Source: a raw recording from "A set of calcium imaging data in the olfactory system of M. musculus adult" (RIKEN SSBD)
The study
Two-photon GCaMP imaging at several levels of the mouse olfactory system, comparing activity during nasal airflow and during odors at several dilutions.

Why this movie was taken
It is one trial of a concentration series that includes guaiacol and acetophenone mixtures and blanks. A living, tracheotomized adult mouse was given a mixture containing guaiacol, 1:300 (name and dilution inferred from the file label; proportions unknown). GCaMP3 reports calcium in olfactory bulb mitral/tufted cells (dendrites in glomeruli, inferred). Artificial sniffing, one cycle per 0.6 s (inferred). Stimulus times were not recorded; odor onset is inferred at about 55 s, offset unknown. Both panels show the same 509 x 24 µm strip. Top: fluorescence, gray, lightly smoothed. Bottom: dF/F against the 48-53 s mean, 4 µm blur: black no change, red +30%, yellow +80%, white +150% or more, blue -25%, cyan -50%. 207 frames, 0.106 s apart, each the mean of 3 scans, cover 48.0-69.8 s of a 73 s recording. No motion or bleaching correction; detector offset not subtracted, so dF/F sizes are approximate. Slow drift or movement could appear as colour.

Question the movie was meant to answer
Does fluorescence change around the inferred odor time, and if so where, when, in which direction and in what relation to the sniff cycle?

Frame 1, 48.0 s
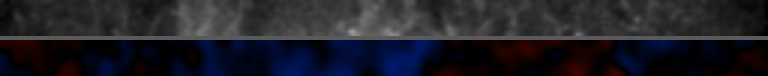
The strip crosses the olfactory bulb of a living mouse at rest, about 7 s before the inferred odor onset. Mitral and tufted cells, the bulb's output neurons, carry GCaMP3, which brightens as calcium enters during synaptic excitation and spiking. Two brighter patches of fine, tangled processes are probably dendritic tufts within glomeruli, separated by dimmer neuropil.

In each glomerulus, sensory axons expressing one odorant receptor excite these tufts, while periglomerular and granule interneurons inhibit the output cells. Other work shows that many olfactory sensory neurons also respond to airflow itself, so each inhalation can drive the bulb without odor. Here the tracheotomy separates breathing from nasal flow, and artificial sniffs about every 0.6 s set the rhythm. The experiment asks how a guaiacol-containing mixture changes that airflow-driven activity: by exciting, suppressing or retiming it.

At this moment calcium is modestly below its 48-53 s average across both bright patches and the tissue between them, and slightly above it in parts of the neighbouring neuropil. Since that average spans about eight sniffs, the tufts may be in a trough between inhalations. Slow drift or small tissue movement could give the same pattern, and one frame cannot separate them.

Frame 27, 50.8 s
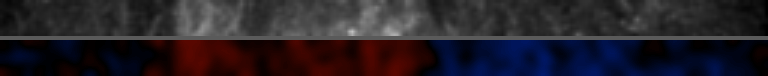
Airflow alone is driving these output cells before any odor, once per artificial sniff. The larger bright tuft, which I call the first and which includes the dimmer tissue beside it, rises at 48.3, 49.0, 49.6, 50.1 and 50.8 s and dips between, swinging about 7% either side of its mean. The small second tuft moves with it. Each inhalation probably excites their sensory axons, and calcium partly clears before the next.

The adjoining neuropil beyond the larger tuft keeps the same rhythm about a quarter of a second out of step, nearly in antiphase. Timing is uniform within each territory and flips at the border, and the processes brighten and fade in place with sideways shifts below about 0.1 µm, so calcium is likelier than movement, though axial motion is not excluded. GCaMP3 can follow such a cycle at reduced depth; in beating heart cells its fluorescence decays in about 0.2 s (PMC4630588). Other work describes glomerulus-specific timing of airflow-driven activity (PMC12506969); lateral inhibition could add to the opposition.

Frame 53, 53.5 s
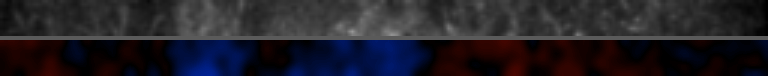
The tufts are still in their airflow rhythm, about 1.5 s before the inferred onset. The larger one peaks once per artificial sniff, near 51.3, 51.9, 52.6 and 53.1 s, and dips near 51.2, 51.7, 52.2, 52.9 and 53.5 s; the small one moves with it. A steady 0.6 s cycle describes nearly all of this, so inhalation-driven sensory input is the simplest source and no slower body rhythm is needed. The low at 53.5 s is an ordinary trough, not suppression by odor.

The adjoining neuropil peaks in each of these troughs, so the two regions hold a fixed lag of about a quarter of a second. Its thin processes and puncta stand out at its own highs, but they stay in place and the whole territory changes in one direction. Labelled dendrites gaining calcium against a steadier background would look like this, whereas a focal shift would have to reverse at the border. Receptors that sense airflow at different phases, or inhibition that delays one group, could set the lag.

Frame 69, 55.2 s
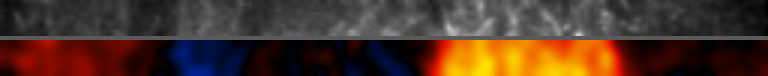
A third glomerulus has abruptly become excited: calcium in its output-cell dendrites climbs from slightly below baseline at 55.0 s to about 60% above it by 55.2 s, several times its earlier swings. The signal stops at sharp borders about 120 µm apart, so the "adjoining neuropil" is better read as a dim glomerulus. Its processes brighten in place, which favours calcium entry over movement. The timing fits the inferred onset, so odor-activated sensory axons are probably releasing glutamate onto these tufts, though persistence is still to be shown.

This glomerulus peaked at 53.5, 54.0 and 54.7 s, so its rise starts from a trough just as its next upswing was due; the first odor-laden inhalation may be driving it. Tissue at the far end, beyond the small second tuft, is up only about 15%. The small tuft sits about 7% below average, no lower than in its usual troughs, and the larger first tuft, next to the third, is near baseline, so inhibition is not shown.

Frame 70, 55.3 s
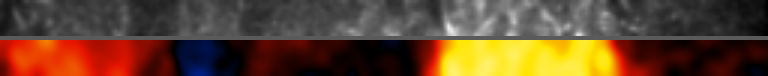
A second region is now joining the odor response: calcium in the far-end tissue climbs within about 0.1 s from roughly 15% to 35% above baseline. The rise fills a glomerulus-sized zone and stops short of the small second tuft, so this is probably another glomerulus whose receptors bind a component of the mixture. It trails the third glomerulus by about 0.1 s; the third is already near 90% and filling in evenly across its tuft. The lag could reflect lower receptor affinity, slower recruitment of its sensory axons or stronger early inhibition; GCaMP3's slow onset prevents a choice.

The small tuft and the larger first tuft lie between these two responders. The small one is still slightly below average, with its deficit shrinking as if it were leaving an ordinary trough, and the larger one stays near baseline. Their neighbours' strong excitation has not visibly deepened any dip, so lateral inhibition remains unproven. Such different changes in adjoining tissue argue against one shared movement.

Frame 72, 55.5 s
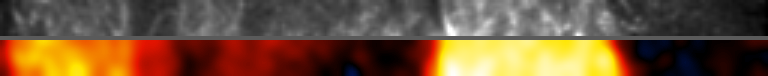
Both odor-driven glomeruli are still gaining calcium, so excitation of their output-cell dendrites is outlasting GCaMP3's initial jump. The third glomerulus climbs from about 90% to 110% above baseline and the far-end one from about 35% to 60%, both within unchanged borders. Continued sensory glutamate release probably adds calcium faster than the cells clear it, though slow GCaMP3 kinetics could also stretch a brief burst into this rise.

The small second tuft recovers over the same 0.2 s from just below baseline to about 13% above it. A high was due near 55.5 s, but this one is already somewhat above its pre-odor peaks, so weak excitation by the mixture may be starting. The larger first tuft is only about 7% up, within its usual airflow swing, and so shows no odor response yet. The tissue beyond the third glomerulus slips from about 7% back to baseline, the falling phase of its own sniff cycle rather than inhibition.

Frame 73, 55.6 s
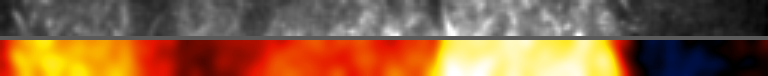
Another strong response is starting: the larger first tuft jumps within about 0.1 s from about 7% to 40% above baseline. This exceeds its earlier swings, and its fine processes and puncta brighten in place while the small second tuft beside it stays near 15%, so calcium entry is likelier than shared movement.

Its rise comes about half a second after the third glomerulus's, nearly one artificial sniff. A second odor-laden inhalation could therefore have recruited it; later recruitment of lower-affinity receptors within one sniff, a slower-arriving component or brief inhibition of its output cells are alternatives. A rhythmic high was due about now, so the odor drive may be adding to an airflow upswing.

The third glomerulus reaches about 120%, patchily 100-140%, and the far-end one about 70%, both in smaller steps than before, suggesting their rise is slowing. Tissue beyond the third dips just below baseline, the trough of its usual cycle.

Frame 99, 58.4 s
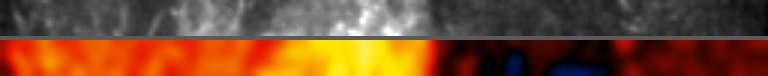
The glomeruli now diverge: the third shuts down while the first tuft becomes the strongest responder and pulses once per sniff. The third peaks near 120% at 55.7 s, halves by 56.6 s, is under 10% by 57.9 s and reaches baseline about 58.5 s, with only faint ripples on the way down. The first tuft peaks at 55.8, 56.5, 57.0, 57.6 and 58.2 s, at about 90-105%, with troughs of 55-70% between. Each inhalation therefore seems to renew its drive, and its swings of about 20% are three times its airflow ripple. The pulses fall about half a cycle away from its pre-odor highs, so the odor is retiming its output as well as strengthening it.

Its first pulse crests only about 0.1-0.2 s after the third's peak. Because it stays active, odor removal alone is an unlikely cause of the third's collapse; sensory adaptation or inhibition from periglomerular cells could be. The small second tuft joins from about 55.8 s, reaches about 60% at 56.6 s and pulses slightly later than the first. The far-end glomerulus peaks near 90% at 55.9 s and settles, also rippling, to about 45%.

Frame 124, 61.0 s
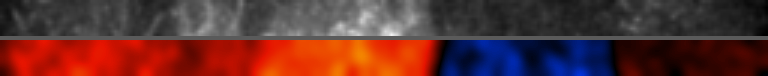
The third glomerulus falls silent: its output-cell calcium sinks below baseline after about 58.5 s, to 5-10% under by 59-61 s, and its sniff rhythm vanishes, from swings of about 6% before odor to under 1%. The tissue just beyond its border keeps swinging by about 5% on every sniff, so the third has lost its airflow-driven activity itself, and shared movement cannot explain it. Its sensory neurons may have adapted, or inhibition may be holding its tufts down; afterhyperpolarization is another possibility.

The first tuft instead pulses on every sniff, at 58.8, 59.4, 60.0 and 60.6 s, with peaks falling gently from about 85% to 70% and troughs from about 50% to 36%. Its drive is thus renewed each inhalation while slowly weakening. The small second tuft peaks about 0.2 s later in each cycle, which makes it seem to dip at the first's highs, and it slips toward 20-25%; the far-end glomerulus pulses and declines to about 30%. The mean of the tissue beyond the third creeps up to about 11%, perhaps a weak late response.

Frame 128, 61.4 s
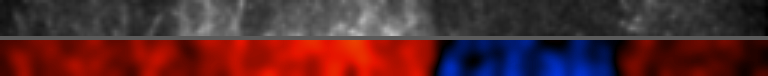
The first tuft gives another sniff-timed pulse, then drops to its lowest level since its response began. Its calcium rises from about 36% at 60.9 s to about 57% at 61.1 s, half a second after the high at 60.6 s, and falls to about 27% by 61.4 s. This pulse is smaller than those before it and the fall goes below every earlier trough, so drive is weakening beyond the ordinary cycle; GCaMP3 clears calcium as quickly in the preceding cycles.

The far-end glomerulus slides from about 30% to 16% without its usual ripple. A loss of drive shared by two responders could mean the odor is being removed, though sensory adaptation remains possible. The small second tuft, which peaks later in each cycle, holds near 18-20%. Tissue beyond the third glomerulus reaches about 18% at 61.2 s, the next of its regular sniff-timed highs. The third stays about 10% below baseline and flat, so its airflow-driven activity is still missing while its neighbours pulse.

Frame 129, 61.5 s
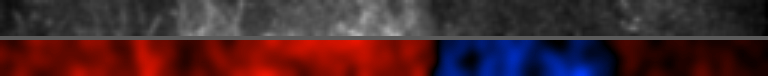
Odor-driven calcium is still draining from the first tuft, from about 27% to 19% above baseline in this 0.1 s. That is below every trough since its response began, so this looks more like drive ending than the usual pause between inhalations. If the 0.6 s rhythm holds, its next rise should begin within about 0.2 s; failure to rise would point to loss of the odor or to adaptation.

The small second tuft and the far-end glomerulus fall with it, to about 12-14%. Tissue beyond the third glomerulus slips from about 10% to 5%, the falling phase of its own sniff cycle after its high at 61.2 s. The third remains about 10% below baseline without a visible rhythm, so neither recovery nor deeper suppression is shown.

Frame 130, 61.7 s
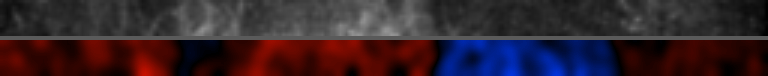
The first tuft does not receive the renewed drive that was due about now, 0.6 s after its pulse at 61.1 s. Its calcium slips further, from about 19% to 10% above baseline. Ten pulses at sniff spacing came before, so a missed beat suggests that the odor drive itself has stopped, through odor removal or adaptation.

The small second tuft falls fastest, from about 12% to 2% within 0.1 s, and the far-end glomerulus drops from about 14% to 7%. Loss of drive in three glomeruli at once fits odor removal better than separate adaptation in each; the small tuft's own sniff cycle probably sharpens its fall. The third glomerulus stays about 11% below baseline within unchanged borders, so deeper inhibition is not shown, and the tissue beyond it sits at the low of its rhythm near 5%.

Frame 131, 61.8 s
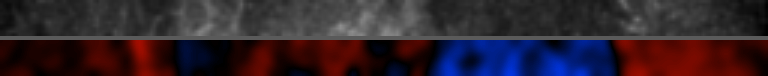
The first tuft keeps losing calcium when another sniff-driven pulse should have begun. It falls to about 5% above baseline, with small spots just below it, 0.7 s after its 61.1 s pulse. The far-end glomerulus is also near 5% and the small second tuft is at baseline, so all three responders have lost their odor drive within about half a second, most simply because the odor is leaving.

Tissue beyond the third glomerulus does the opposite, rising from about 5% to 13% in 0.1 s. It was also high at 61.2 s, so this is its next sniff-timed upswing rather than a new odor response, and it shows that the nasal rhythm continues while the first tuft fails to follow it. Its processes and puncta brighten in place, which fits calcium better than movement.

The third glomerulus stays about 12% below baseline and flat.

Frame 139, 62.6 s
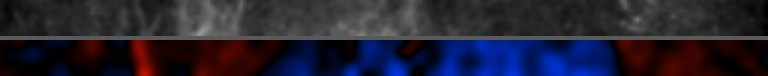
The first tuft's odor response has ended: no pulse arrives near 61.7 or 62.3 s, and calcium passes baseline at about 62.0 s and settles around 5% below, deeper on the side nearer the third glomerulus. Its airflow ripple has gone too, so its output cells are receiving neither odor nor airflow drive, or are held down by inhibition. The far-end glomerulus reaches baseline. Two glomeruli ending together make odor removal likely.

One thin process in the dim zone beside the far-end glomerulus stays about 15% bright, fading much more slowly than the tufts; it may belong to another cell type or to a slowly clearing dendrite.

The tissue beyond the third still cycles with the sniff, with highs at 61.9 and 62.4 s and lows near 62.2 s and, by 62.6 s, falling again. The small second tuft cycles too, slightly later, at 62.0 and 62.6 s. The nasal rhythm therefore continues while the first tuft and the third, about 12% below baseline, stay flat.

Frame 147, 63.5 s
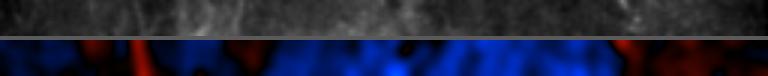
The odor response does not restart; airflow still drives some glomeruli while two stay silent. The tissue beyond the third glomerulus peaks at about 12% near 63.0 s, one sniff after its previous high, and is back near baseline by 63.3 s. The small second tuft follows about 0.2 s later in each cycle, low at 62.9 and 63.5 s and slightly high at 63.2 s. This fixed lag is how glomeruli with different airflow timing would behave.

The first tuft shows no pulse and its deficit spreads more evenly, to about 10%, while the third holds near 13-14%. Both have nearly lost the sniff ripple that their neighbours keep, and both deficits lie deeper than their pre-odor troughs, so tonic airflow-driven activity has probably been switched off. Sensory adaptation, inhibition or slow afterhyperpolarization could do this; bleaching or focal drift would not abolish the rhythm in only two territories. The thin process beside the far-end glomerulus keeps its raised calcium.

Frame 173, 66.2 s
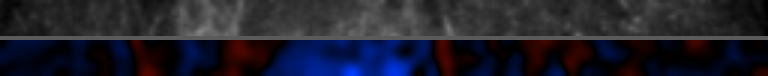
The third glomerulus regains its airflow drive. Its output-cell calcium is flat at about 13% below baseline to 64.6 s, apart from a hint of a rise at 64.2 s. It then begins to pulse once per sniff, reaching -4% at 64.8 s, +2% at 65.5 s and +9% at 66.0 s, with troughs lifting from -11% to -6%; at 66.2 s it is falling through baseline into the next trough. The rhythm and the mean level return together, within the territory that odor excited, while the first tuft stays about 10% low and almost flat. Its sensory neurons are probably recovering from adaptation, or inhibition is lifting. Puncta and a thin process at its edge become clearer from 64.8 s, as expected when calcium returns to them.

The small second tuft and the tissue beyond the third keep cycling about 0.2 s apart, around or slightly below baseline. The slow process beside the far-end glomerulus fades to a few percent, and no odor response reappears.

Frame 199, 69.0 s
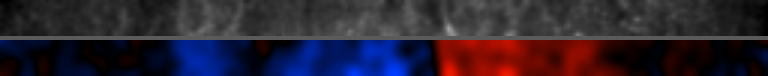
The third glomerulus passes from recovery to mild excitation, pulsing on every sniff. Calcium in its output-cell dendrites peaks at about 13% above baseline at 66.6 s and 17-18% at 67.2, 67.8, 68.3 and 69.0 s, with troughs near 0-5%. The swings are slightly larger than before odor and keep nearly their old place in the cycle, so its sensory neurons have probably regained airflow drive. The mean, about 10% above its pre-odor level, suggests a rebound from adaptation or inhibition.

A returning odor response is unlikely, since the first tuft stays about 10% low and the far-end glomerulus near baseline. The small second tuft also cycles, about 0.2 s later, so it is low when the third peaks. Processes and puncta in the third brighten in place with each pulse, and the elevation again fills the odor-responsive territory, so this is a glomerulus-specific change in calcium.

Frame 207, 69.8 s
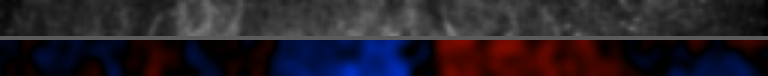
The third glomerulus keeps its late, mild excitation through one more sniff cycle. Calcium falls from about 17% above baseline at 69.1 s to about 4% at 69.3 s, returns to about 16% at 69.6 s and eases again. Output cells here are again following each inhalation, around a mean roughly 10% above the pre-odor level, probably restored airflow drive with some rebound.

The small second tuft runs about 0.2 s later, low near 69.0 and 69.5 s and close to baseline at 69.3 and 69.8 s, and the tissue beyond the third cycles almost with the third. These neighbours keep the same fixed lags as before, so they probably respond to different phases of the same airflow. GCaMP3 smooths the response, so the ripple shows when drive peaks but not the spikes within a sniff.

The first tuft stays about 10% low with only 1-2% of ripple. Its airflow drive has thus not yet returned, through longer adaptation or sustained inhibition, although a small contribution from slow drift cannot be excluded.

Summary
In the olfactory bulb, sensory axons excite mitral/tufted dendrites within glomeruli, while local interneurons can restrain them. GCaMP3 reports the resulting calcium, not spikes directly. Before odor, the first, second and third glomeruli and the tissue beyond swung by about 5-7% on every 0.6 s sniff; the first and small second tufts peaked about a quarter of a second away from the third and the tissue beyond. From 55.0 s the third glomerulus became excited, reaching about 120% above baseline by 55.7 s. The far-end glomerulus followed within about 0.1 s, the first tuft from 55.6 s and the small tuft by 55.8 s. The third fell to baseline by 58.5 s, then to about 13% below it and lost its sniff rhythm. The first tuft gave ten sniff-spaced pulses, peaking near 105% and ending at 61.1 s, then also went flat and about 10% low. The third regained its rhythm from 64.8 s and was mildly raised, about 10% on average, from 66.6 s to the end.

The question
Largely answered. Fluorescence clearly rises near the inferred onset, in glomerulus-sized territories: the 55.3 s frame shows strong third and far-end responses beside nearly unchanged first and second tufts. The 61.4 s frame shows opposite directions, with the first tuft still raised and the third below baseline. By 62.6 s the responses have ended; at 69.8 s the third is mildly raised and the first low. The changes are locked to a 0.6 s cycle. The first tuft's ripple triples during odor, from about 7% to 20%, and moves by about half a cycle; the third's disappears and returns. Timing is uniform within a glomerulus, flips at borders and comes without measurable sideways motion, and the rhythm is lost in some glomeruli while others keep it, so calcium is far likelier than movement. In the blank trial the ripple stays steady in all of these, the first tuft is not retimed and no undershoot appears, but the far end still rises about 15-20%, so part of its response may be residual odor or the flow switch. Absolute sniff phase was not recorded, and one mixture cannot separate guaiacol from its partner.

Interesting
1. The third glomerulus goes from excitation to loss of airflow rhythm to a slightly raised, rhythmic state. Sensory adaptation or inhibition, then rebound, could explain this. I am confident of the sequence, not the cause. In other work, suppression of mitral/tufted calcium during odor survived GABA-B block, which argues for feedforward inhibition rather than presynaptic inhibition (PMC8578712). Image sensory axons and output dendrites together: if the axons keep their airflow rhythm while the dendrites fall silent, inhibition is the better answer.

2. Neighbouring glomeruli start up to half a second apart and last very different times: about 2.5 s above 20% in the third, 6 s in the first. In three other odor trials of the series the first tuft's pulses also end near 60.6-61.2 s, so its end probably marks odor removal, whereas the third stops on its own. Different receptor affinities, mixture components or inhibition could stagger the output. Confidence is high for the differences, low for the mechanism. Present each component alone across dilutions, with a photoionization detector timing delivery.

3. Odor shifts the first tuft's peak by about 0.3 s, half a sniff, and the same shift appears with the weaker guaiacol mixture and with an acetophenone mixture. The odor-driven and airflow-driven inputs may arrive at different phases, or inhibition that sets the airflow phase may be overridden. Confidence in the shift is high. Record nasal flow, vary sniff rate, and co-image a calcium-insensitive red marker to remove any remaining axial motion.

